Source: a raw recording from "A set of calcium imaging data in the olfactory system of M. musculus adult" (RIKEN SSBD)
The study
In vivo two-photon GCaMP imaging of the adult mouse olfactory system (sensory neuron cell bodies, their axon terminals in glomeruli, mitral/tufted cells), made to compare activity during nasal airflow and during odors at several dilutions.

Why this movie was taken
It is one of many recordings, a full-field odor trial in a living, tracheotomized mouse. GCaMP3 (brighter when calcium rises) reports mitral/tufted cells, inferred to be dendrites in glomeruli. The odor is valeraldehyde 1:100 (dilution inferred from the file name), with artificial sniffing, one cycle per 0.6 s (inferred). Stimulus times are not recorded; onset near 55 s is inferred from signal timing in sampled trials of this series, and offset is unknown. Both panels show the same 509 x 509 µm field, 1.99 µm per pixel. Left: fluorescence in gray. Right: dF/F against the 48-53 s mean; black no change, red +30%, yellow +80%, white +150% or more, blue -25%, cyan -50%. There are 88 frames, 0.429 s apart, 39.9-77.3 s of an 81 s recording, as a 3-frame running mean. No motion or bleaching correction; detector offset not subtracted. Single sniffs cannot be resolved; fast flicker or banding may be aliasing.

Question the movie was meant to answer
Does calcium signal in this field change around the inferred odor time, and if so where, in which direction and for how long?

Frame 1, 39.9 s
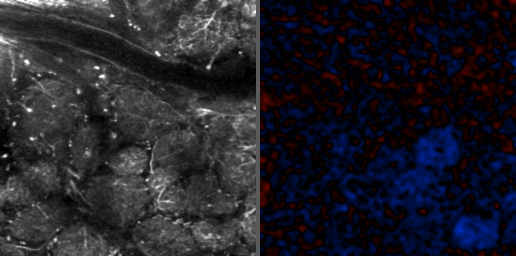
This is the glomerular layer of a living mouse olfactory bulb, where mitral and tufted cells receive smell input. Sensory axons expressing the same odorant receptor converge on one or a few glomeruli and release glutamate onto the mitral/tufted dendritic tufts, while periglomerular and short-axon cells shape that drive, largely by inhibition. GCaMP3, inferred to be in mitral/tufted cells, fills rounded glomerular neuropils packed side by side; one sparsely labelled tuft shows its branches individually, and a large blood vessel crosses the field as an unlabelled band. Because each glomerulus inherits one receptor's tuning, valeraldehyde, a five-carbon aldehyde, should excite some, leave others unmoved and perhaps suppress a few through lateral inhibition.

The odor is probably still about 15 s away, so the tissue should be receiving only artificially sniffed air, which can itself drive sensory neurons mechanically. Most glomeruli sit near their reference level, with only speckled noise, but two whole glomeruli are about 10% dimmer than their 48-53 s mean, and the neuropil between them partly shares the dip. Their dendrites therefore hold less calcium now than they will shortly before the inferred onset. The match to glomerular outlines, with structures holding position to about 0.1 µm, favors a glomerulus-specific fluctuation in ongoing or airflow-driven activity over tissue movement; one frame cannot show how long it lasts.

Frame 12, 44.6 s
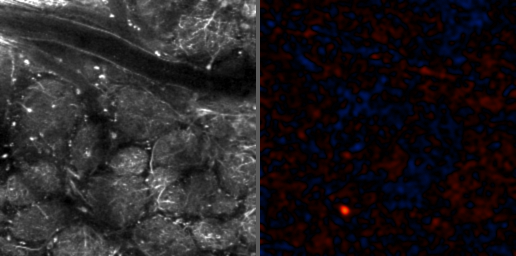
A small structure between glomeruli has become persistently active, while the two dim glomeruli have returned to reference. Their recovery was nearly complete within about 0.9 s: calcium in those tufts dipped only briefly, perhaps through a momentary drop in airflow-driven input or a burst of local inhibition.

The new signal is a compact spot, roughly soma-sized, in the darker tissue beside a large glomerulus. It appears near 41.6 s, climbs for about two seconds to roughly +50% at 43.8 s and is still above +40% at 44.6 s, while the adjacent neuropil barely changes. This is probably a juxtaglomerular cell active without odor: in other work about 90% of odor-responsive juxtaglomerular neurons fire without odor in vivo [PMC3578271]. External tufted cells burst intrinsically, but at about 2-3 bursts per second in slices [PMC5776129], so a rise lasting seconds would need a train of bursts or sustained firing. A bright process drifting into focus remains possible.

One small, compact glomerulus rises by 5-9% and fades. The surrounding structures stay in place to about 0.1 µm, so a real fluctuation in its input is likelier than lateral tissue shift. No field-wide response has begun, as expected before odor.

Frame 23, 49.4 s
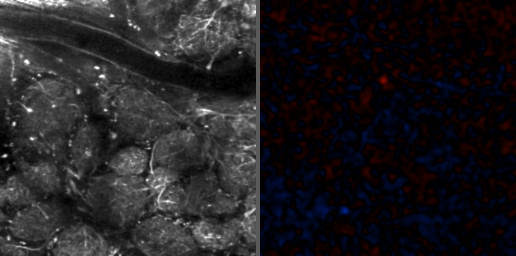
The juxtaglomerular cell has ended its active episode, and calcium has fallen back. Its spot weakens by 45.5 s and is nearly gone by 46.3 s, after roughly 4 s of elevation. This rise and single decay, while neighbouring structures hold their positions, favours a finite active episode over a process drifting into focus. Extrusion and buffering, plus GCaMP3's own slow release of calcium, probably set the decay. By 49.4 s the cell sits about 10% below reference; since that reference is the 48-53 s mean, it may fire again before 53 s, which later frames can test.

The bright, compact glomerulus near the centre rises weakly twice, to about +7% at 45.1 s and +5% at 46.8 s, and at 46.3 s a spot in the adjoining edge of the large glomerulus beneath it rises too; both are gone by 47.6 s. Fluctuating airflow-driven input to the tufts could do this. Lateral tissue shift is unlikely, because structures there hold position to about 0.1 µm, though the changes are small.

No odor-like response has begun, though quiet after 48 s is partly built in by the reference window.

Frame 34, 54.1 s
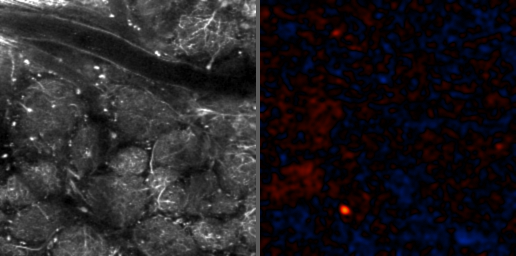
The juxtaglomerular cell has fired again, as the last note allowed. Its calcium is still below reference at 50.2 s, passes it near 51.3 s and climbs steadily to about +50% by 54.1 s, with little change in the glomerulus beside it. A second episode in the same place, about 10 s after the first began, supports repeated activity over a process drifting into focus. Episodes this long and far apart are unlike single intrinsic bursts of external tufted cells, which recur at about 2-3 per second in slices [PMC5776129], so intrinsic and network causes both remain open. Since its rise overlaps the reference window, its true increase is somewhat underestimated.

The compact central glomerulus dips, rises together with its neighbour and dips again between 50.2 and 52.4 s, by only 3-5%. Such reversals probably reflect fluctuating or aliased airflow-driven input.

A small glomerulus on the same flank as the bursting cell begins to rise by 53.2 s and reaches about +6% at 54.1 s, when a larger one above it joins weakly; another, on the far side, stays slightly dim. These could be the first odor responses, since onset is only inferred, but they remain within the range of earlier spontaneous changes. Whether they persist should decide.

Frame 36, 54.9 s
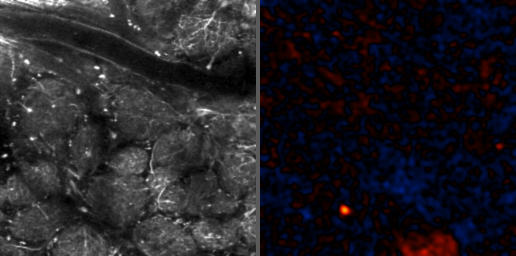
One glomerulus cut by the field edge has just switched on, probably the first odor-driven response. Its mitral/tufted tuft shows no rise at 54.5 s, yet by 54.9 s its half nearest the field edge is up by roughly 10-15% while the tissue around it stays near reference. Because each frame is averaged with the next, this is a diluted glimpse of a steeper rise beginning about one frame later, near 55.4 s. The signal grows toward the field edge, where the scan arrives last, so it may show the tuft being caught just as it switched on; neighbours on the same scan lines are still silent. A coherent jump in one tuft, close to the inferred onset, fits convergent sensory axons releasing glutamate together. Persistence must still separate this from a spontaneous event.

The small and large glomeruli on the bursting cell's flank fade to reference by 54.9 s, so they were probably spontaneous or airflow-driven. The bursting cell remains high, having begun before any odor response. Weak dimming around the central glomeruli spreads slightly, but it was already present before the new activation, which argues against lateral inhibition from that glomerulus as its origin.

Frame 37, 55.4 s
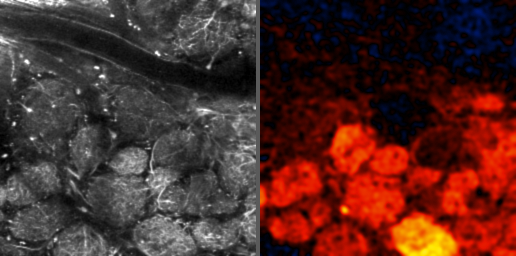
Valeraldehyde drive has probably now reached much of this glomerular sheet. Within one 0.43 s step, the edge glomerulus climbs to roughly +60-80%, and many others on this side of the vessel rise to about +20-35%; since averaging blends in the next frame, their true onset is probably an abrupt jump at about 55.8 s. The increases fill whole tufts and stop at their borders, as expected if each receptor-defined set of axons excites its own mitral/tufted dendrites. At 1:100, an aldehyde probably recruits many receptors, including low-affinity ones.

Selectivity remains: one large oval glomerulus among responders and the large vessel-facing one barely rise, and another above the compact central one stays at reference. The sparsely labelled tuft across the vessel reads about -3%, no lower than it dipped before odor, so no suppression can be claimed there. The faint rise between tufts may include out-of-focus neuropil.

The edge glomerulus's graded first rise may partly reflect line-by-line scanning, though its neighbours at the same level stayed quiet, supporting earlier or stronger drive. The central dimming has reversed, so it was not lasting suppression.

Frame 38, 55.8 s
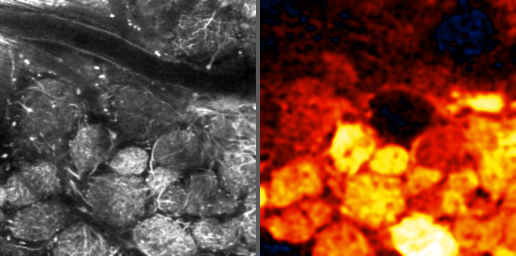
The odor-driven excitation is still building: mitral/tufted calcium roughly doubles or more in most responding glomeruli within this 0.43 s step. The edge glomerulus reaches about +130-150%, the compact central one and its neighbours about +70-90%, and a flattened structure beside the vessel rises from about +20% to about +80%, brighter in its core. Sustained glutamate release from sensory axons, probably amplified by external tufted cells, could drive this, along with GCaMP3's slow rise. The three-frame average also stretches an abrupt onset into a ramp.

Recruitment is broader than in the last frame: the large oval glomerulus that barely rose now reaches about +25-30%, as does the large vessel-facing tuft, consistent with weaker or later input. The glomerulus above the compact one stays at reference, ringed by rising tissue, so it probably lacks effective receptor input or has it offset by inhibition. The sparsely labelled tuft still reads about -3%, inside its pre-odor range, so it shows neither clear excitation nor clear suppression. The bursting cell is now hard to tell from its active neighbours.

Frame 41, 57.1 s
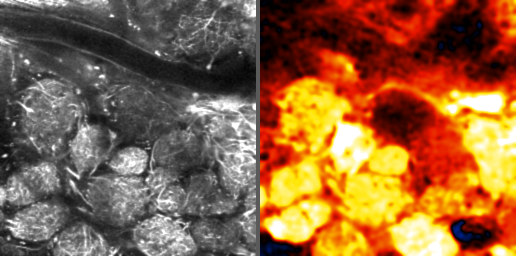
The glomeruli are now separating into different response time courses under presumably continuing odor. The large glomerulus on the vessel-facing flank, weak at 55.8 s, climbs to about +75-80% by 56.7 s and then levels off; late recruitment probably reflects slower or lower-affinity receptor input accumulating over sniffs. The edge glomerulus peaks near 56.2 s and eases slightly while remaining high.

Two tufts behave oppositely. In the edge glomerulus's small neighbour, mitral/tufted calcium falls from about +55% at 56.2 s to about +5% by 57.1 s, with a crescent at its rim about 10% below reference. A wedge-shaped tuft beside the compact central glomerulus falls as fast, from about +75% to +20%. Allowing for the averaging, their excitation lasted only about a second. Excitation followed by such a collapse fits periglomerular or short-axon inhibition overtaking the sensory drive; the borders hold still, so tissue shift does not explain it. Nearby tufts also weaken, while most others hold, arguing against general adaptation.

Across the vessel, some neuropil reaches about +30%, and the sparse tuft reads at reference. The quiet glomerulus rises by about 9%, perhaps from out-of-focus signal.

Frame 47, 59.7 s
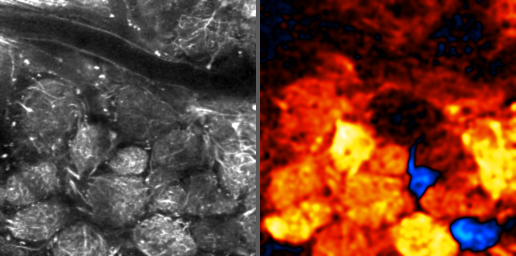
Excitation is now receding across most glomeruli while suppression deepens in two places. The edge glomerulus's small neighbour falls below reference across its whole tuft, to about -25% by 59.7 s and lower still in places; because its crescent filled in and stayed, inhibition explains it better than tissue shift.

The wedge-shaped tuft beside the compact central glomerulus drops from about +20% to below reference by 57.5 s, then more slowly to about -30%. A thin process along the border dims with it, probably a dendrite of the same cell or cells. Its neighbours hold their outlines and stay raised, so local inhibition probably silenced ongoing, calcium-maintaining activity; odor suppression of the sensory axons themselves is the main alternative. In other work suppression of mitral/tufted glomeruli grows as the excitation around them grows [PMC11908152].

Elsewhere decay rates differ: the structure beside the vessel falls from above +150% in its core to about +30%, and the large vessel-facing glomerulus more than halves, while the edge glomerulus and the tall one flanking the compact glomerulus remain near +80-100%. This decline is now general, so adaptation or odor offset is plausible. The quiet glomerulus returns to reference alongside its surroundings, supporting out-of-focus contamination earlier.

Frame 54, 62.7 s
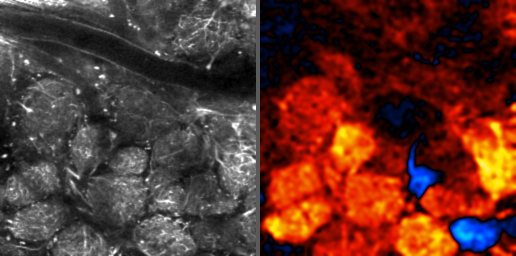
Excitation and suppression are now uncoupling: most responding mitral/tufted tufts lose calcium gradually, while the two suppressed tufts stay near -30%. The compact central glomerulus falls from about +50% to +15-20%, its tall flanking neighbour from about +100% to +60%, and the glomerulus bordering the small suppressed tuft from about +80% to +55%. The glomerulus at the field edge farther toward the vessel eases least, from about +85% to +70%. Such unequal, smooth decay suits adaptation, which in other work with prolonged odor lay mostly in the sensory neurons [PMC4585128]; odor offset followed by slow clearance remains possible.

The suppressed tufts neither deepen much nor rebound, so inhibition probably persists, or it has already silenced most of their calcium-maintaining activity. A strip beside the small one also slips below reference from 61.8 s.

The quiet glomerulus sinks to only about 2-3% below reference across a growing patch. Weak inhibition, earlier masked by out-of-focus excitation, could explain this, but so small a change cannot be separated from slow baseline drift.

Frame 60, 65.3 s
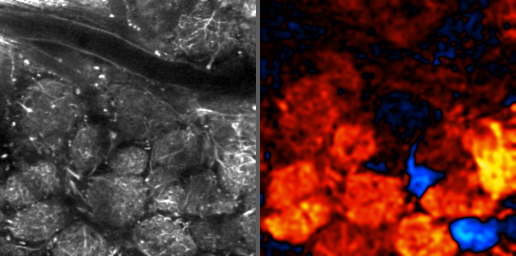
Most tufts are still being driven while their gains diverge further, and one glomerulus now drops out of step with the rest. The tall one flanking the compact central glomerulus holds near +60% to 63.1 s, loses much of that by 64.4 s, then slows to about +30%. The compact glomerulus itself sinks to reference. The field-edge glomerulus toward the vessel stays near +70% throughout. The earlier juxtaglomerular episode decayed within one to two seconds, so passive clearance poorly explains these sustained signals; continuing drive is likelier, fading unequally through adaptation or inhibition.

The two suppressed tufts remain near -30% without rebound, so their inhibition is probably maintained too. In the quiet glomerulus, a weak dimming of about 3% spreads from a patch to most of the tuft while the tissue around it stays near or above reference. Its match to the tuft hints at local inhibition, but the change is too small to exclude drift. The sparse tuft stays within its pre-odor range.

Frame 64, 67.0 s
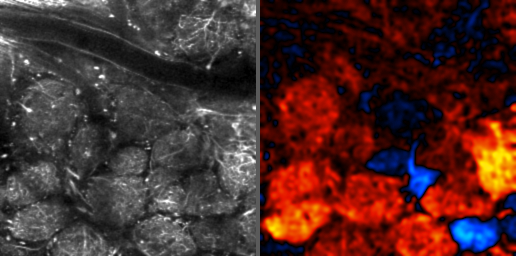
The compact central glomerulus has now switched from excitation to suppression, becoming the third tuft to fall clearly below its pre-odor level. Its lower edge is already dim at 65.3 s; by 66.1 s most of the tuft is about 8% below reference, and it then changes little. Neighbouring borders hold still, and the same tuft slips below reference before 67 s in two repeat recordings of this field, so tissue shift or chance is unlikely. Fading drive alone should only return the tuft to reference, so inhibition from periglomerular or short-axon cells is probably outlasting the excitation; adaptation of airflow-driven sensory input below its resting level is another possibility.

The tall glomerulus flanking it, on the bursting cell's side, loses calcium too, from about +30% to +10%, pausing near 65.7-66.6 s. The slowing seen earlier was therefore only temporary, and sustained drive there is probably fading or being inhibited. The oval tuft on the opposite side stays weakly raised, near +10-15%. The large glomerulus below weakens slightly, while the field-edge glomerulus toward the vessel stays near +65-70%. Such unequal change favours local control, though odor offset with glomerulus-specific aftereffects remains possible. The earlier suppressed tufts show no rebound.

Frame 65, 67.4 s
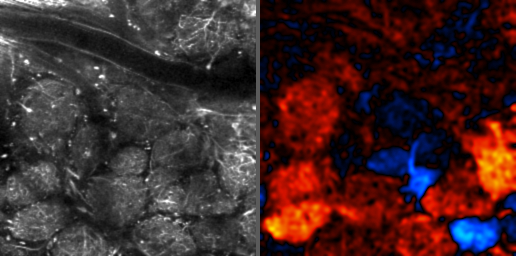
Several tufts lose calcium together in this single 0.43 s step, so excitatory drive is probably being withdrawn from a group of glomeruli at once. The oval tuft beside the compact central one falls from about +10% to just below reference, the tall tuft on its other side from about +10% to reference, and the large glomerulus below from about +25% to +13%, its lower rim staying higher. The field-edge glomerulus toward the vessel, steady until now, drops from about +65% to +50%, and the edge glomerulus from about +30% to +20%.

Such a coordinated drop points to odor offset near 67 s. A momentary dip in airflow-driven input could also do it, but in two repeat recordings of this field most of the same tufts drop in the same step, which favours a timed event over chance. The decline is unequal: the large vessel-facing glomerulus, which was also slow to be recruited, has hardly changed. The compact tuft deepens slightly, while the first two suppressed tufts barely change, so their inhibition probably outlasts this loss of excitation.

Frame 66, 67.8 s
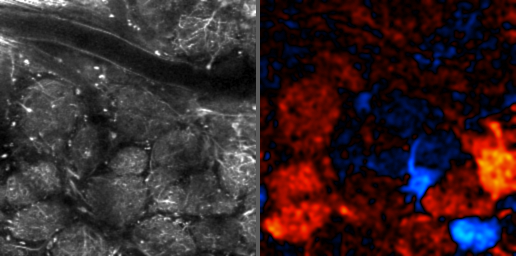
The coordinated loss of excitation continues and spreads, so odor offset near 67 s gains support over a momentary dip in airflow-driven input, although the running average partly smears one step across frames. The strongly driven glomerulus on the flank opposite the small suppressed tuft, little affected a step earlier, falls from about +40% to +25%. The large vessel-facing glomerulus, nearly steady last time, now declines too, from about +18% to +12%, so this late-recruited tuft also loses its drive late. The large one below the compact tuft approaches reference. The field-edge glomerulus toward the vessel still holds near +50%, so any withdrawal of drive acts unequally or clears slowly there.

The compact central tuft moves the other way, recovering from about -11% to -4%, while the oval one beside it dims slightly across its whole neuropil, to about -5%. Inhibition of the compact tuft may be lifting as its excited neighbours quieten, but this tuft also fluctuated before odor, so persistence must decide. The first two suppressed tufts stay low, with their inhibition apparently slower to release.

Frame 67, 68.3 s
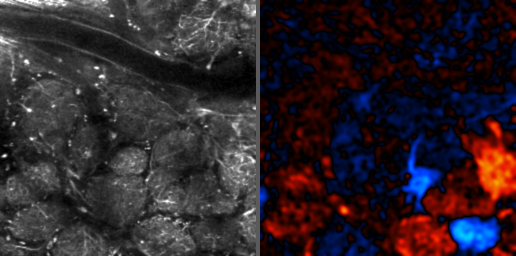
Excitatory drive keeps draining from the glomeruli on the flank opposite the small suppressed tuft, further supporting odor offset near 67 s. Mitral/tufted calcium in the large vessel-facing glomerulus falls from about +12% nearly to reference, and its two more strongly driven neighbours drop from about +26% to +17% and +8%. The tall glomerulus beside the compact central one, and one at the nearby field edge, slip about 5% below reference, perhaps because inhibition or adapted airflow input outlasts the odor.

Withdrawal of drive does not explain everything. The compact tuft returns to reference, consistent with inhibition lifting, and the glomerulus bordering the small suppressed tuft rises from roughly +12% to +20% across its neuropil. Disinhibition or rebound could drive that rise; persistence should decide. The oval tuft stays about 4% below reference. The field-edge glomerulus toward the vessel eases to about +35-40%, and the first two suppressed tufts stay low.

The juxtaglomerular cell that was active before odor is active again: at its site a compact spot stands out at about +50% as the surrounding neuropil fades, so it is not simply following its neighbours.

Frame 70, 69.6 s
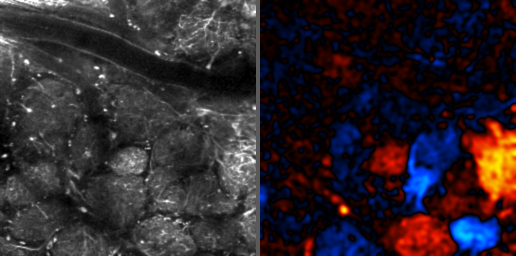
Two tufts are being excited anew while others lose calcium, so this phase carries aftereffects beyond simple odor withdrawal. The compact central tuft climbs steadily from reference to about +20% across its whole neuropil, and the field-edge glomerulus toward the vessel reverses its decline, rising from about +37% to +60%. Release from inhibition, a post-odor rebound, or recovering airflow-driven input could each do this. Both rises also occur at this time in two repeat recordings of the field, though the compact tuft's is weaker there, which argues against a chance fluctuation.

The oval tuft between them turns down again to about -11%. Excited neighbours may now be inhibiting it, though these opposite changes do not prove a connection.

The glomeruli on the opposite flank fade to near reference, which still fits odor withdrawal. The glomerulus bordering the small suppressed tuft keeps its rise near +24%, and the first two suppressed tufts stay low. The juxtaglomerular cell climbs further, to about +75%, as its surroundings fade. Other work has found juxtaglomerular cells that respond to odor offset [PMC3578271], but this cell was also active before odor, so its timing here may be coincidental.

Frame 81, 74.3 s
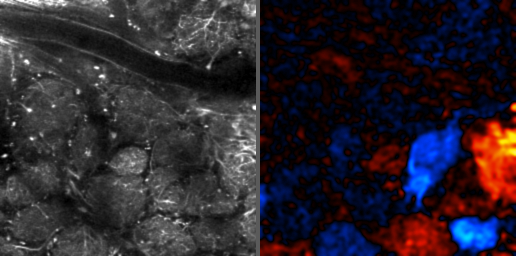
Suppression now spreads through the oval tuft and levels off, while the renewed excitation beside it fades. Mitral/tufted calcium in the oval falls from about -11% to nearly -20% by 71.3-71.7 s, then holds near -20% across the neuropil, and its raw fluorescence is visibly dimmer. A thin process leaving its far end dims in parallel, probably a dendrite of the same cells. The body of the field-edge glomerulus meanwhile eases from about +65% to +40%, while one corner strengthens from about +30% to +45%, and the compact central tuft stays near +20% until 72.6 s before roughly halving.

The oval does not recover as these neighbours weaken, so my suggestion that they inhibit it loses support; long-lasting periglomerular inhibition, or reduced airflow-driven input, fits better. The first two suppressed tufts also stay low.

The juxtaglomerular cell stays near +75% to about 71 s, then fades to about +10% by 74.3 s with its position fixed, another finite episode of several seconds.

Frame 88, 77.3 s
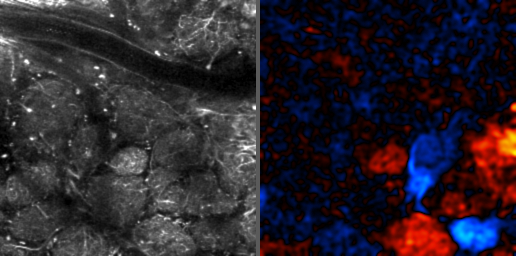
Suppression is lifting in the oval tuft, while the first two suppressed tufts stay low. Mitral/tufted calcium in the oval rises smoothly across the neuropil from about -20% to -10%, and the process leaving its far end recovers with it. The wedge-shaped tuft abutting it stays near -33%, as does the thin process along their shared border near -27%, supporting that process as the wedge cells' dendrite. Such sharp separation favours glomerulus-specific inhibition, or lost airflow-driven input, over bleaching.

The glomerulus bordering the small suppressed tuft climbs from about +20% to +35% by 76.4-76.9 s; the compact central one strengthens slightly, to about +15%. The field-edge glomerulus loses calcium, its body falling to about +20% while its corner stays near +40%, where a subset of dendrites probably remains driven. Renewed airflow drive or disinhibition could explain the rises.

The recording thus ends about 22 s after inferred onset with most tufts near reference, but several still excited or suppressed. If the drop near 67 s was odor offset, these are aftereffects lasting at least 10 s; without a stimulus record that cannot be proved.

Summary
Each glomerulus gathers sensory axons that mostly share one odorant receptor. The axons excite mitral/tufted tufts, and local interneurons inhibit them. GCaMP3 here reports the summed calcium. Before odor (39.9-54.5 s), two whole tufts dipped by about 10% and recovered, and a juxtaglomerular cell was active twice, from about 41.6 and 51.3 s. Probable odor drive shows at 54.9 s in one edge glomerulus, reaches many tufts by 55.4 s and peaks near 56-57 s; allowing for the three-frame average, the true onset is an abrupt jump within about 55.4-55.8 s. Two tufts switched from roughly one second of excitation to lasting suppression by 57-60 s. Most excitation then decayed unequally, with a coordinated drop at 67.4-68.3 s that is probably odor offset. Afterwards some tufts rose again and the oval one was suppressed for several seconds. At 77.3 s most tufts were near reference, some remained raised and others low.

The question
Largely answered. Calcium clearly changes around the inferred odor time: whole tufts rise up to their borders, mostly on one side of the vessel, by up to about +150%. Many increases last about 12 s, until the drop near 67.4 s; a few persist or return by 77.3 s. Two tufts stay about 30% below reference from roughly 59 s to the end; the compact and oval tufts dip later and transiently. Two repeat recordings of the same field give nearly the same time course in most glomeruli (correlation after onset 0.94 or higher), including the suppressed tufts and the drop near 67.4 s, while pre-odor fluctuations mostly do not repeat. The changes are therefore locked to the trial, and odor from about 55 to 67 s explains them best. Percentages are approximate, because detector offset was not subtracted. Without stimulus times or a blank-air trial, odor cannot be fully separated from any airflow change made with it.

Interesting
1. The small and wedge-shaped tufts are excited briefly and then held near -30%, in all three recordings, with no rebound 10 s after the apparent offset. Suppression below the pre-odor level means ongoing, probably airflow-driven, activity was removed. I am confident of the suppression, not its cause: interneurons, or odor inhibiting the sensory neurons themselves. One study of juxtaglomerular cells argued for glomerular circuits [PMC3578271], whereas imaging of sensory axons has detected inhibitory responses in glomeruli [PMC7335155]. Test: image sensory terminals in the same glomeruli, pause airflow, and block GABA receptors.

2. After the drop near 67.4 s, the field-edge tuft recovers from about +36% to +60%, the compact tuft goes from -11% to about +20%, and the oval sinks to -20%; repeats show the same pattern, weaker in the compact tuft. This suggests offset-locked rebound or disinhibition rather than chance. I am confident of the timing, not the mechanism. Test: vary odor duration with recorded valve and sniff times.

3. One juxtaglomerular cell has three episodes, from about 41.6, 51.3 and 67 s, each lasting 4-7 s. Similar episodes occur within a few seconds of these times in both repeats. They are much slower than external tufted bursting in slices, about 2-3 per second [PMC5776129], so I no longer favour intrinsic bursting; the last could be an offset response, but the first two begin before odor. I am sure it is one site, unsure of cell type or cause. Test: targeted recording and filling, with blank trials and synaptic blockers.

